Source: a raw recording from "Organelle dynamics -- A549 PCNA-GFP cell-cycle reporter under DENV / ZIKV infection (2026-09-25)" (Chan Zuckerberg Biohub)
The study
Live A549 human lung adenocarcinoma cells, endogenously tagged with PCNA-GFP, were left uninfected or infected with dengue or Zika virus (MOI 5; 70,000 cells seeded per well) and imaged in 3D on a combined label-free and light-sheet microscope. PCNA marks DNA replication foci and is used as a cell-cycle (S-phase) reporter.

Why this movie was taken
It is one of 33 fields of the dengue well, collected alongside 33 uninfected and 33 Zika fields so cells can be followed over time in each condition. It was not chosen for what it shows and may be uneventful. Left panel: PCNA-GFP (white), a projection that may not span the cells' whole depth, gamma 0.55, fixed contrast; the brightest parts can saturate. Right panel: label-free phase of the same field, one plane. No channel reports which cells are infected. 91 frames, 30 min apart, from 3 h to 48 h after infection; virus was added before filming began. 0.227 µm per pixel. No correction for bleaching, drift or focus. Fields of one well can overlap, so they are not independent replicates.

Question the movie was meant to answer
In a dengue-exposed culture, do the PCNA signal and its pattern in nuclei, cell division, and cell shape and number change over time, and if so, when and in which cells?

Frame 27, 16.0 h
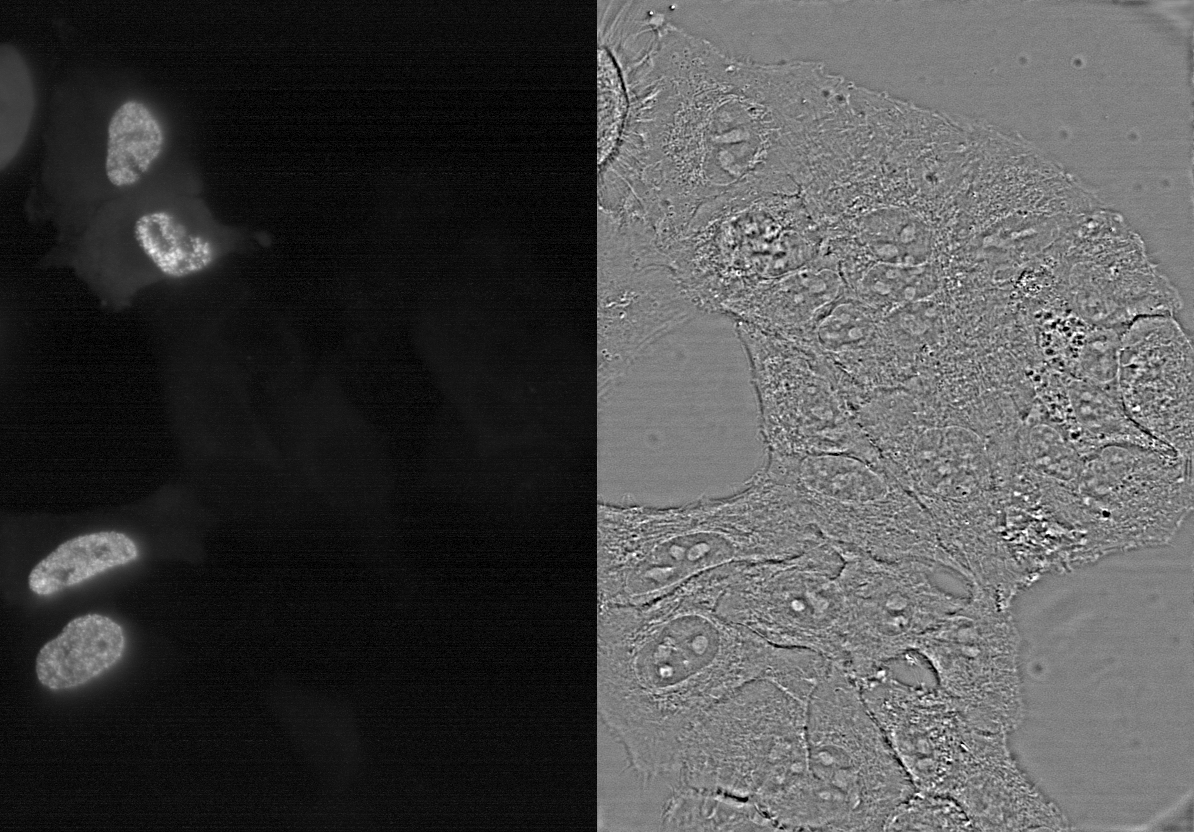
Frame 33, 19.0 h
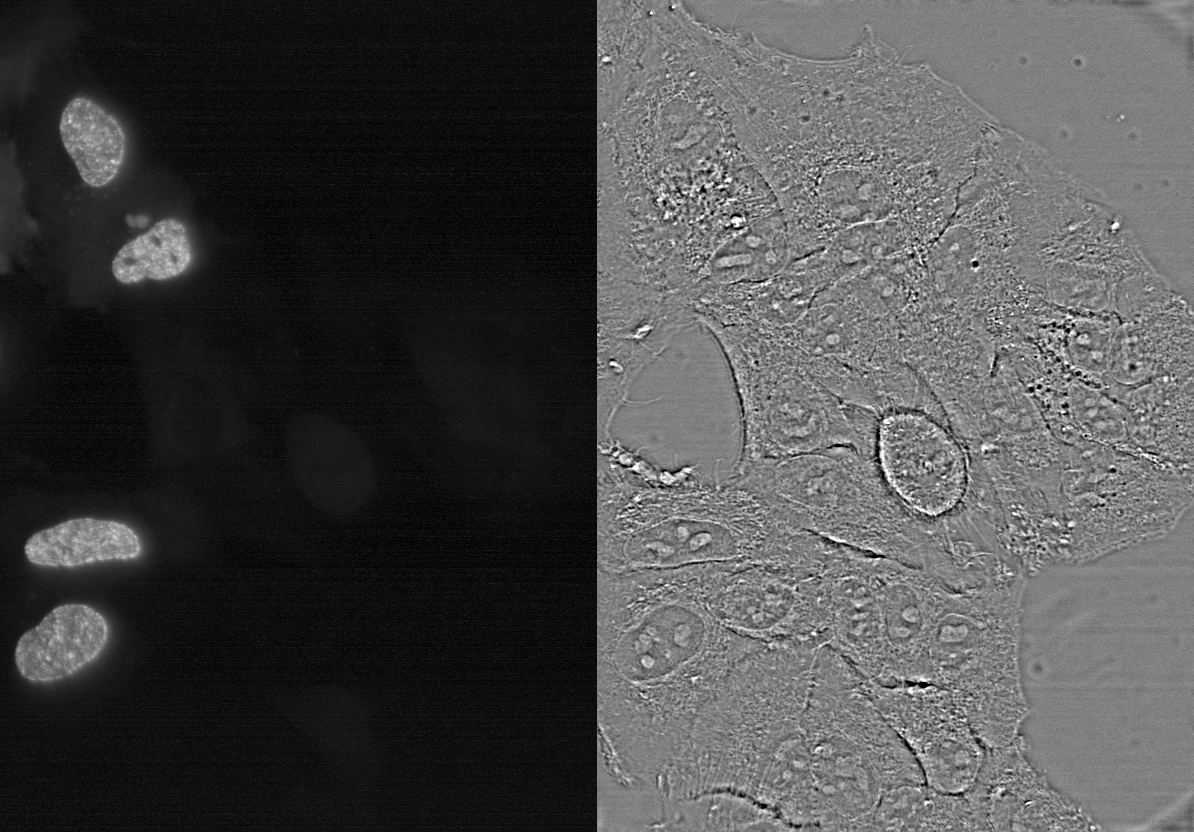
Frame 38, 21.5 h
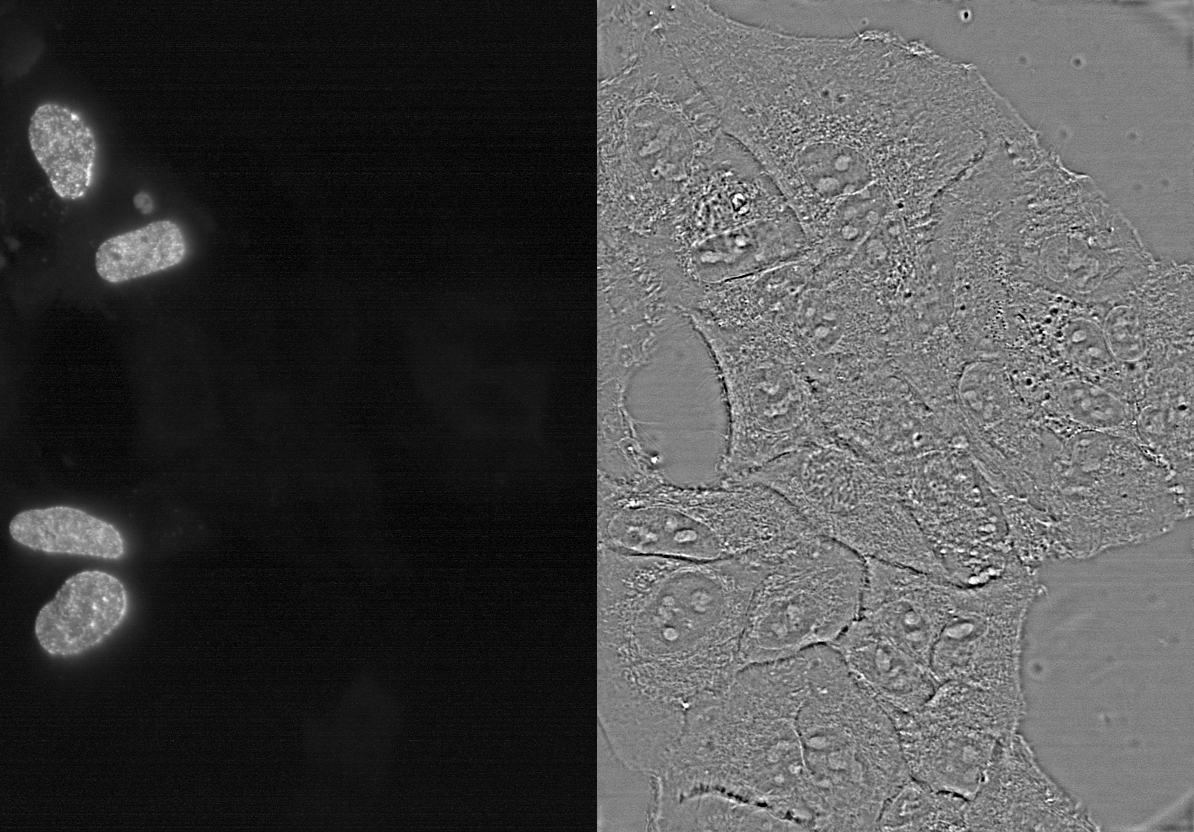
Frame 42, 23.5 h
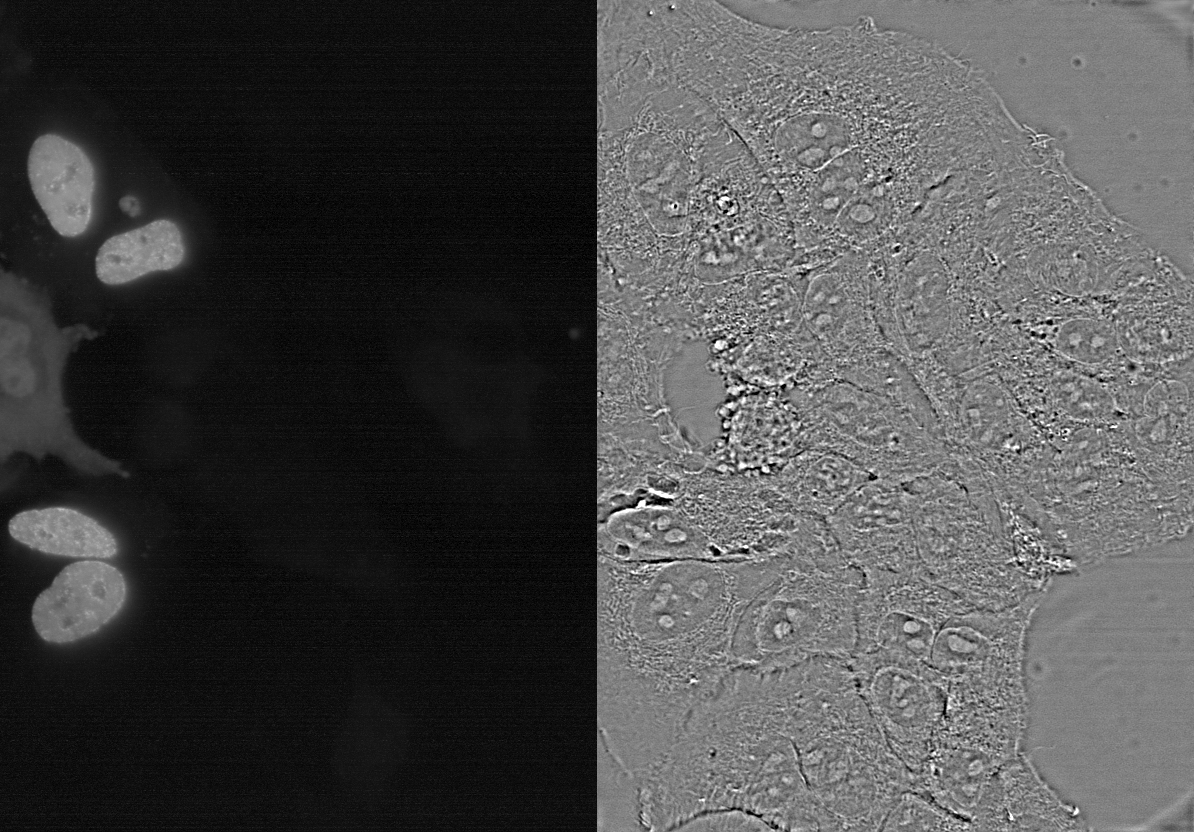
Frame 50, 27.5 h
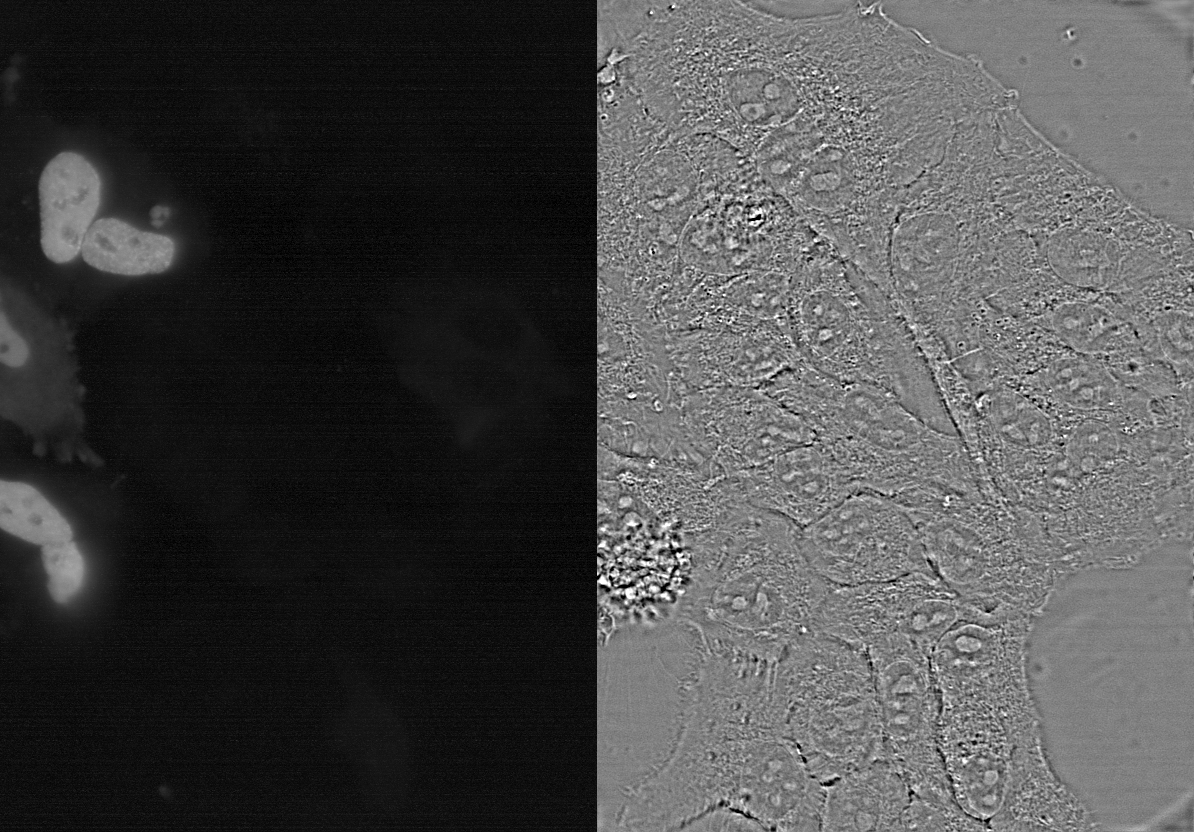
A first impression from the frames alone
A PCNA-containing inclusion seems to pass from a GFP-poor cell to the second tip daughter, whose nucleus later folds around it. Seen: from about 4 h a GFP-bright spot sits on a compact clump in or over a GFP-poor cell. At 10.5-14.5 h the second daughter extends PCNA-positive protrusions toward it. By 16-18 h the compact clump has become scattered granules over the daughter's nucleus, with small PCNA-bright bodies beside that nucleus. These become a rounded cluster with darker centres (26-27.5 h), meet the nucleus at 28.5-29 h and overlie it. A PCNA-poor patch and then a notch form there, and the nucleus becomes deeply lobed by 41.5-48 h with nucleoli kept and no visible mitosis. Established: epithelial cells can engulf apoptotic fragments or whole neighbours, and a large internalised body can deform a nucleus or disturb division. Inference: the daughter took up the inclusion, which may both indent the nucleus and contribute to its failure to divide. The sister also fails to divide without a visible body, so the two effects may be separate. Simple overlap of two cells, or a micronucleus, remains possible.

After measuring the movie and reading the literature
Debris joins a cell whose nucleus later folds
In one cell of one movie, a small GFP-bright lump that looks like cell debris moves into the outline of a neighbouring lung cancer cell, stays there for more than 30 hours and lies for some hours in a deep fold of that cell's nucleus, but whether it is inside the cell or causes the fold is untested, and folded nuclei also occur without any such lump, including in uninfected cells.

The test that would settle this, a 3D stack showing whether the body is inside the cell, could not be run here, and the causal test in the single available cell came out mixed. What follows is one cell in one movie.

Seen: a lump of refractile material with a GFP-bright spot is present from 4 h over a GFP-poor region next to the bright cell at the colony tip, as part of a faint disc about 10-12 µm wide. When the GFP-poor cell rounds up at 7 h the disc lies beside it, so it is not that cell's nucleus and may never have been inside it. Between 15 and 16.5 h the clump moves onto the nucleus of the second daughter and spreads into granules within that daughter's GFP footprint; a GFP spot then appears on the far side. The phase clump is followable in 8 of 8 frames across the transfer and the GFP peak is similar before and after, although the spot is hidden by the nucleus for about an hour. It existed before the parent divided, which argues against a micronucleus. It stays with this cell to 48 h.

The body reaches the nuclear edge at 29 h and overlies it afterwards. Solidity falls from 0.96 to 0.91 at 37 h and 0.75-0.79 by 45-48 h, while the sister stays at 0.96-0.985. The deepest concavity lies within 4 µm of the body in 13 of 13 frames at 39-45 h, but in only 4 of 14 at 28-34.5 h, 0 of 6 at 36-38.5 h and 0 of 6 at 45.5-48 h. A shallow notch starts near the body at 28-29.5 h, is 5-8 µm from it at 30-35 h, and the two meet again at 39 h. That fits the body settling into a fold at least as well as the body making it.

Untested: internalisation, PCNA content, cause of the fold. At least six folded or lobed nuclei without a visible body were found by eye in three other movies, one uninfected, so folding needs neither body nor virus. The sister, without a body, also fails to divide. The body predates any plausible dengue effect. A projection can superpose separate objects, so overlap is not contact, and debris on the upper surface remains possible.

Engulfment by epithelial cells and host-nucleus deformation by engulfed cells are known; PMC5505699 is the nearest I opened. The only new part would be slow interphase folding around so small a remnant, which I put at 10%.

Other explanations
1) Body settles passively in a concavity formed by centrosome/microtubule forces, late-infection change or crowding by the sister nucleus: about 55% for the folding. For: a notch exists away from the body at 30-35 h and the body reaches it by 39 h; body-free concave nuclei; sister nucleus abuts from about 26 h. Against: sister does not fold. 2) Debris adhering to the upper surface and carried along: about 25%. For: wandered across cells before 15 h; a single phase plane cannot place it. Against: disperses within the cell outline, then stays over 30 h. 3) Micronucleus or nuclear bleb: about 8%. For: bodies emerge at the nuclear edge at 17-18 h in S phase, just after the spot was hidden. Against: spot exists from 4 h, before the parent divides; phase clump tracks through. 4) Cytoplast fusion or two superposed cells: about 7%; no second boundary seen after 17 h. 5) Intrinsic nuclear abnormality: an uninfected lineage has lobed nuclei through a division; but D2 was smooth (0.96-0.97) until contact. 6) Sisters share cytoplasm after failed cytokinesis: nuclei abut and PCNA intensities converge, though a boundary is visible at 15.5 h; undecided. 7) Display artefact: saturation 0-0.2% of nuclear pixels; drift or bleaching cannot create a local fold; no spliced frame noticed. The projection can make two objects at different depths look as if they touch, so 'overlies' does not mean 'presses on'.

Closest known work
Nearest opened: PMC5505699 (opened, passages): whole live mitotic cells engulfed by adherent epithelial cancer cells, hosts more often multinucleate. Same: time-lapse uptake of a neighbour and a link to division failure. Differs: whole live cell, not a small debris-like body. PMC10907354 (opened, passages): review; crescent-shaped host nucleus and blocked cytokinesis in entosis. Same: host nucleus deformed around engulfed material. Differs: large vacuole holding a whole cell. PMC10356898 (opened, passages): dead-cell uptake by RPE1 epithelial cells. Same: non-professional phagocyte. Differs: nuclear shape not followed in the passages read. Abstract only: PMC9816111, entosis-like process with mitotic disruption; PMC5127043, nanoparticles and binucleate macrophages; PMC4350100, lobulation from mis-localised microtubules, supports rival 1; PMC7354628, flavivirus protease and nuclear pores. Left as new, if true: slow interphase folding around a spot about 4 µm across; shown in one cell and not as cause.

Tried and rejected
Automatic tracking of the clump drifted off target; replaced by hand-seeded positions and then by all-frame positions refined locally between them (still seeded by hand, and the 36 h point of a check was on the wrong granule and dropped). A first segmentation returned nothing. An automatic six-movie census of nuclear solidity and small bodies was rejected because cytoplasm and touching nuclei leaked into masks; the folded-nuclei count is therefore by eye, with no denominator. Corpse brightness as an autofluorescence reference used roughly placed regions and is not relied on. S-phase ends in the sisters about 22 h and 22.5-23.5 h after starts at 12.5 and 15.5 h: compatible with shared cytoplasm but not specific.

